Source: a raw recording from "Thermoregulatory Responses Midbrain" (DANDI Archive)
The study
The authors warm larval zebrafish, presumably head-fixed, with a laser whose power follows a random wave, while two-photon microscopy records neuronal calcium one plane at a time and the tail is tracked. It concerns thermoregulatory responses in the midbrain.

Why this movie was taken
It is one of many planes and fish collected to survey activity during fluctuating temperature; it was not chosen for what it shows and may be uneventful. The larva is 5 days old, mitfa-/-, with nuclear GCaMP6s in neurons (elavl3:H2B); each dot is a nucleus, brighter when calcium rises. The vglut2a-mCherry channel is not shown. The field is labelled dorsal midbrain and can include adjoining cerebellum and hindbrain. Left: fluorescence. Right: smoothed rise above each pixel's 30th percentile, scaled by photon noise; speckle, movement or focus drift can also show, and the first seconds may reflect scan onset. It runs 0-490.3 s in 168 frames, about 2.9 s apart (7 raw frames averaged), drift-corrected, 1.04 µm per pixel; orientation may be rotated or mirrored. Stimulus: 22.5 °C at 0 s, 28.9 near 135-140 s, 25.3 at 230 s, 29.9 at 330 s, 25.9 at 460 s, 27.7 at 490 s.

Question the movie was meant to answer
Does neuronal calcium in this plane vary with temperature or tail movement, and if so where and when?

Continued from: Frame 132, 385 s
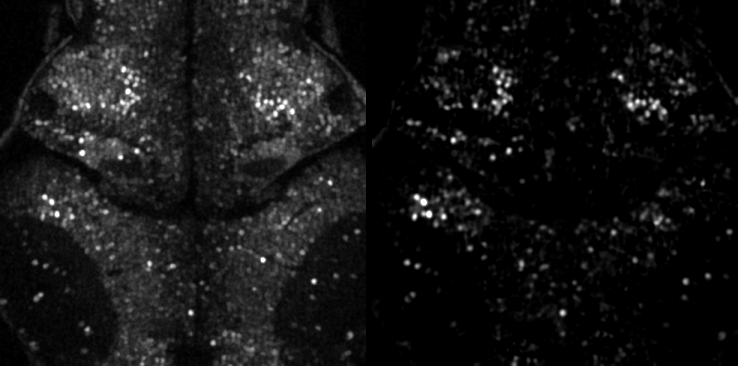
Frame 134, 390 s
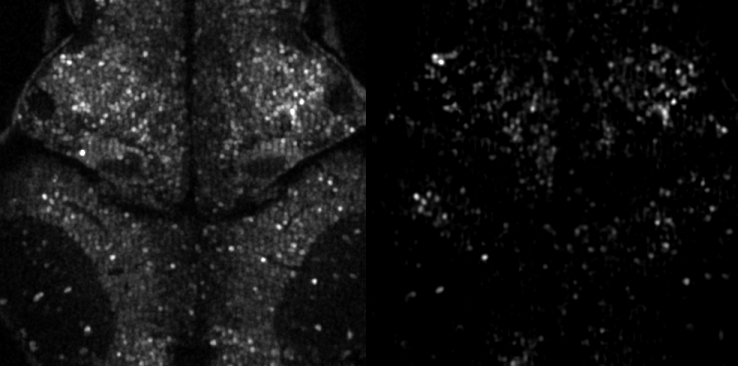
The joint activity in the putative hindbrain and the stronger tectum is running down. By 388 s, most bright hindbrain nuclei on both sides, the row just behind the cleft and the stronger tectal assembly have dimmed in place, with little change in texture, as expected when firing falls and nuclear GCaMP6s decays. The weaker tectum opposite changes little. Because the row fades with its neighbours, it more likely carried real activity than my depth-shift caution at 385 s implied.

The next step is harder to read. By 390 s one hindbrain group beside the neuropil-poor midline region and the row are lost, while a bright pair appears near that side's lateral edge and weak cells spread toward the midline. The opposite side keeps about as many bright cells, but rearranged, and its lateral field gains calcium. Coarser texture across the hindbrain suggests that movement or a depth shift caused much of this swap. Several nuclei of the tectal assembly stay recognisable while weakening, so that decline is probably genuine. The water is almost level at 27.5-27.6 °C, so the fall more likely marks the end of an arousal or swim-related state, or of a brief response to the cooling before it, than a change in temperature level.

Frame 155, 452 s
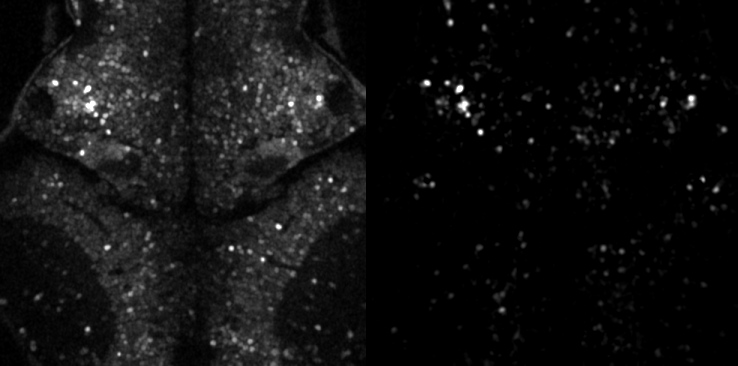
The putative hindbrain stays active through the slow, uneven cooling, but its firing narrows from broad populations on both sides to compact groups that swap sides. At 399 s, bands of modestly active cells flank the midline. By 411-414 s one side has a broad lateral population and the other a compact cluster, while the medial ring of nuclei fires again. At 423-432 s the two sides are roughly balanced. A dense group dominates one side at 435-443 s; by 452 s it has mostly faded, leaving a few bright lateral cells, while a small chain opposite becomes the strongest signal. Local excitation, perhaps with mutual inhibition across the midline, could concentrate firing this way.

These episodes do not simply follow swimming. The tail moves for 17% of 420-430 s, when the lateral clusters are modest, and only 1-3% of 430-450 s, when the dense group is brightest. The lateral clusters therefore need not report ongoing movement, although they might bias a later turn. The clearest depth change of the recording, at about 432-440 s, may sharpen the apparent handover.

The tectum shows small patches and, at 434 s, one modest posterior band on a single side, just after the water drops from 27.2 to 26.0 °C. A short chain at 432 s and an opposite column at 440 s, both just behind the cleft, are brief and may partly reflect depth shifts.

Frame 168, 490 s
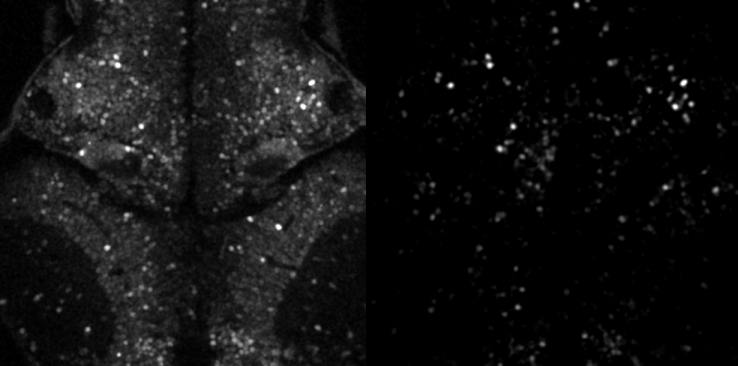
The putative hindbrain runs down around the second cool point, near 460 s, then surges on both sides as the water rewarms. The bright chain from 452 s gives way to broader, weaker firing on both sides by 458 s, with weak tectal and front-group activity on one side. Most of this is lost by 470 s. At 476 s many neurons on both sides, with the medial ring of nuclei, brighten in one step, about three-quarters as strong overall as the 238 s surge, and they are fading by 479 s. This bilateral surge follows the cool point by about 16 s rather than 8 s, when the water has warmed to 27.1 °C. Early rewarming therefore remains a possible trigger for such surges, but two cases at different delays do not establish it, and a small depth disturbance coincides. The ring is the same cell group seen many times before and shows its strongest response here. A compact lateral group is brightest at 484 s and persists at 490 s, while the opposite side keeps only a few bright cells, again consistent with shared drive and side-specific persistence.

Across the movie, hindbrain groups recur without following temperature level and often with the tail still, whereas most posterior tectal bursts come as the water cools.

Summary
In other larvae, heat-sensing neurons feed hindbrain circuits that help select swims, while the tectum mainly processes vision. Here, judged by shape alone, the plane holds tectum, putative cerebellum and hindbrain, and front clusters that may be habenula or pretectum. Nuclear GCaMP6s follows sustained firing over seconds.

A widespread calcium rise at 0 s, strongest in the front clusters, faded within seconds. A similar rise in a larva whose water had not yet warmed points to scan onset. Lateral hindbrain clusters then fired repeatedly, sometimes together (18, 79, 85, 112, 317-320 s), sometimes unequally (141, 244, 264-285, 440, 490 s). Broad bilateral hindbrain surges peaked at 238 s and, more weakly, at 476 s. Posterior tectal assemblies burst at 73, 153-161, 208-214, 276, 299, 349-355 and 382 s, often one side first. A small ring of nuclei beside the hindbrain midline fired in at least nine separate episodes.

Shared drive, with local excitation prolonging firing on one side, would explain the hindbrain patterns, but that is inference. Depth changes altered some apparent swaps.

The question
Yes for temperature change, tentatively; little evidence for temperature level; not resolved for tail movement. Regional hindbrain and tectal calcium did not follow temperature level convincingly. Warming rate did better. Of 697 nuclei, 199 correlated with this larva's rate of temperature change (|r| above 0.4, positive or negative), against 0-21 when temperature records from three other larvae were substituted, and the relation held in both halves of the movie. However, imaging depth also changed with warming rate, and only 35 nuclei remained after allowing for depth and tail movement. The clearest surviving signal is posterior tectum, more active in cooling on both sides (partial r about -0.43 and -0.45). The tail was almost still from 20 to 120 s, yet hindbrain clusters fired repeatedly, so ongoing movement is not required. The joint surges at 53 and 85 s fell in the only windows of that period with any tail movement (1%). Later paramedian activity rose with frequent tail movement, but so did depth change, and 10 s averages are too coarse to align bouts.

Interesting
1. Posterior tectal bursts favour cooling. Except at 73 s, each large burst came when the water was cooler than 10 s before. This could be a cooling signal, or arousal triggered by cooling. The association is moderately secure in this one plane; the cause is not. Repeat controlled cooling steps in darkness, with volumetric imaging to remove depth effects. That would also test why one side led by about 6 s at 153 and 349 s.

2. Lateral hindbrain clusters switch between joint and one-sided firing, even with the tail still. They could set a turning bias rather than report movement. In other larvae an anterior hindbrain circuit alternates slowly, and warmth quickens its switching (PMC10171858). Recurrence is certain; identity and function are guesses. Align single-cell traces with tail direction, then silence one side and test turning.

3. The ring of nuclei beside the midline, on one side in this plane, fires irregularly (12, 56, 106, 141, 164, 188, 235, 414 and 476 s), each time rising within a few seconds and fading over about 10 s. Largely the same nuclei recur from 56 s on, independently of measured depth change. It may be a small mutually exciting assembly linked to brief motor or arousal events. I am confident that it recurs, not what it does. Register the cells to an atlas and compare each event with single tail bouts.

